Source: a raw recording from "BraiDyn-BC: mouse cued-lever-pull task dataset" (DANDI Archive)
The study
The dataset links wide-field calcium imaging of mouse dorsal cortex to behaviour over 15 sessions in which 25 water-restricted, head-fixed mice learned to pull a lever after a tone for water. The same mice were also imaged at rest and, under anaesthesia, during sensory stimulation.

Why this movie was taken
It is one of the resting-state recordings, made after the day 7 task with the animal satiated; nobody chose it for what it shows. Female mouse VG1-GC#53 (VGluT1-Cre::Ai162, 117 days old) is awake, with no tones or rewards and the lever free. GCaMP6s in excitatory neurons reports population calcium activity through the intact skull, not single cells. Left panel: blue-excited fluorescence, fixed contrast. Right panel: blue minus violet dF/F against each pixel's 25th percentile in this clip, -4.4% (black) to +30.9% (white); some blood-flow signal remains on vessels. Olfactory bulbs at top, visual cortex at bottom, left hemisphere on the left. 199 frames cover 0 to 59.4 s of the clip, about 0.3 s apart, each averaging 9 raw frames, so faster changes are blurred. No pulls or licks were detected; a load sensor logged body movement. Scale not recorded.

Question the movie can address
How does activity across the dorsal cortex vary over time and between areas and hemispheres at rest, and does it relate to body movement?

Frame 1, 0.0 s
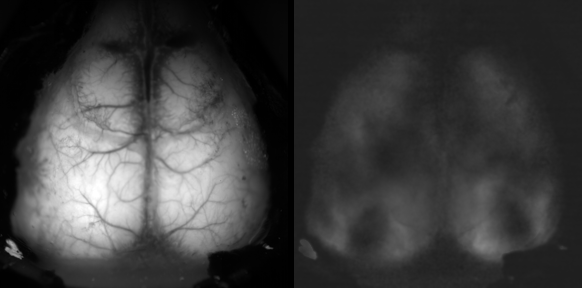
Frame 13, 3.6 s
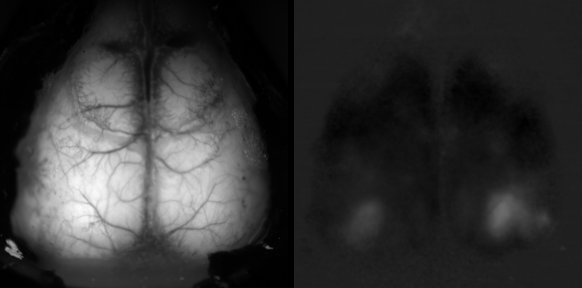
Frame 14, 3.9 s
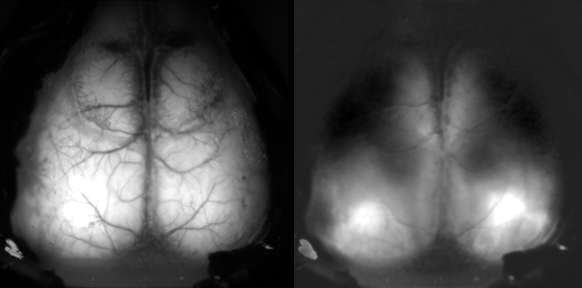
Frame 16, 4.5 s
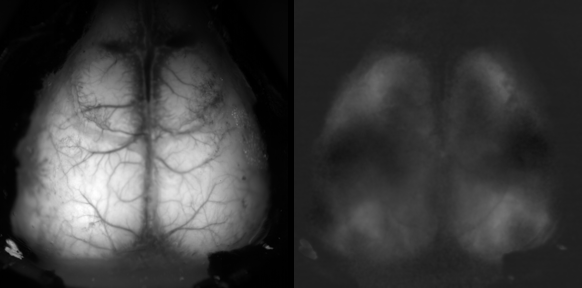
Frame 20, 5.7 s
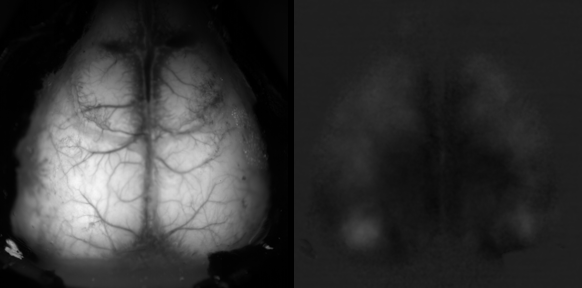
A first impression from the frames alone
A recurring state in which the visual surround is active while the visual core is silent, often alongside lateral or central cortex. The frames show a dark core ringed by activity at 0.0, 14.1, 16.8, 28.8, 49.2, 52.5 and 59.4 s. Apart from 0.0 and 49.2 s, lateral or central cortex is active at the same time. At 28.8 s a left lateral, probably somatosensory, patch is also a low centre within an active surround. Inference: in this state several primary sensory zones may drop out while higher or multimodal areas stay active, for example through feedback without thalamic drive. The notes describe single rings but not this association across areas. Residual blood-flow signal in the core could mimic it.

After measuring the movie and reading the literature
Dark spots in visual cortex, no whole-cortex state
In one resting mouse filmed for a minute, a small spot in visual cortex repeatedly became dimmer than its surroundings, often on both sides of the brain at once, but usually when visual activity was low in general, and no dependable link was found with activity in touch-related cortex.

First, what could not be tested or came out against the finding. The borders of V1, higher visual and barrel cortex need this mouse's sensory-mapping session; pupil and face data were not available either. The proposed cross-area link, which could be tested, failed: the hole score shows no positive correlation with central or lateral cortex in any of five movies.

What is seen is a local pattern. Rings with a dark centre are plain at 0.0 and 14.1 s. In 199 frames a closed hole occurs in 28 left and 27 right frames, 17 of them bilateral against 3.5 expected. Of the seven cited frames five pass on at least one side and one on both. Bilateral hole scores correlate in four of four other movies, but the excess of shared frames there is slight, so strong coincidence is claimed for this clip only.

Most holes are not an active ring around a silent core: the surround exceeds 3% in 2 of 28 left and 6 of 27 right hole frames. They occur when visual cortex is low and a small zone is lower still.

I first explained this by a zone that simply swings more than its surround. A cross-validated check limits that: it accounts for 32% and 27% of hole depth in this movie and for little in several others. The rest is a local deficit shared by both hemispheres here (r 0.63), in movies 2 and 4, but not in 3 or 6. Faster decay after shared events fits 3 of 6 active-ring cases with history here and 11 of 13 elsewhere, though one main-movie ring appears while activity is rising.

Two results favour the reader. The core deficit beyond scaling correlates positively with lateral cortex in five of five movies, significantly in one, and four of seven active-ring frames have higher lateral activity than surround-matched frames. These are small and uncorrected for many tests.

Processing matters. The ring is in blue fluorescence alone, but violet subtraction deepens it. The number of fixed-centre holes falls to 0 or 1 with a 5th or 10th percentile baseline: the core is then at its own floor, so 'silent' is baseline-dependent. Averaging nine frames could blur a fast wave into a ring, skull scatter blurs borders, and a 60 s excerpt of 10 minutes limits the sample.

Imaging was in darkness; thalamic or feedback origin is untested. Nearest known is PMC6510533, on largely bilateral ongoing activity with differences in monocular V1. What remains new is a small geometric detail. The proposed state is not supported.

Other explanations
(1) Quicker decay of the core after shared events, about 15%: at active-ring side-frames the core was higher within the previous 0.9 s in 3 of 6 main-movie cases with history and 11 of 13 elsewhere. Against: at 13.8 s on the right the core had been -1.0% and was rising; normalised decay is quicker in this movie but near absent in movies 3 and 4; regression to the mean favours the count.
(2) The reader's state (primary zones drop out, higher areas active), about 8%. Against: 0 of 5 hole-score links, low surround in most holes, barrel holes not co-occurring here (r -0.09). For: small positive lateral sign in 5 of 5 movies after removing scaling (1 of 5 significant); barrel and visual holes correlate in movies 3 and 6 (0.35, 0.30).
(3) Partial retinotopic activation of V1, about 10%, overlapping the best explanation: the dark patch moves; needs retinotopy.
(4) Processing, about 7% as sole cause: percentile baseline and violet subtraction change count and depth, but the clearest rings survive in blue alone.

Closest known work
Nearest: PMC6510533 (opened, passages): ongoing mouse widefield activity is largely bilateral, less so in monocular V1. Same: bilateral fluctuations and regional differences within V1. What is left: the dark-centred spot geometry and its bilateral coincidence in one clip.
PMC5883328 (opened, passages): arousal depolarises then hyperpolarises V1, only hyperpolarises LM and barrel cortex. Same: V1 and neighbours differ in time course. Differs: locked to running or pupil; here load is unrelated (r 0.13).
PMC5550430 (opened, passages): induced V1 epileptiform events engage homotopic sites in higher areas. Differs: pathological.
PMC5328594 (opened, passages): spontaneous cortical motifs; no such ring in the passages read.
PMC5218535 (abstract only): areas bordering V1 have biased, complementary retinotopy.

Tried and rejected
Pure amplitude scaling: my first account, rejected as sufficient (about 30% of depth). Violet-only origin: rejected, though it deepens holes by about 40% (L) and 17% (R). Joint barrel and visual dropout: absent here, modest in movies 3 and 6, absent in 2 and 4. Quicker decay as a general cause: not in movies 3 and 4. Saturation: none in ROIs tested. Movie load: r 0.13.
Could not be run: V1, higher-visual and barrel borders from this mouse's mapping session, pupil and facial movement, the full 10 min session, raw 30 Hz frames. Caveats: zones from the same movie's hotspots, others by eye; many tests, uncorrected; 60 s clips; 3 mice. Seven literature searches (35 include these topics) showed no ring report in titles or openings, which is weak evidence of absence.

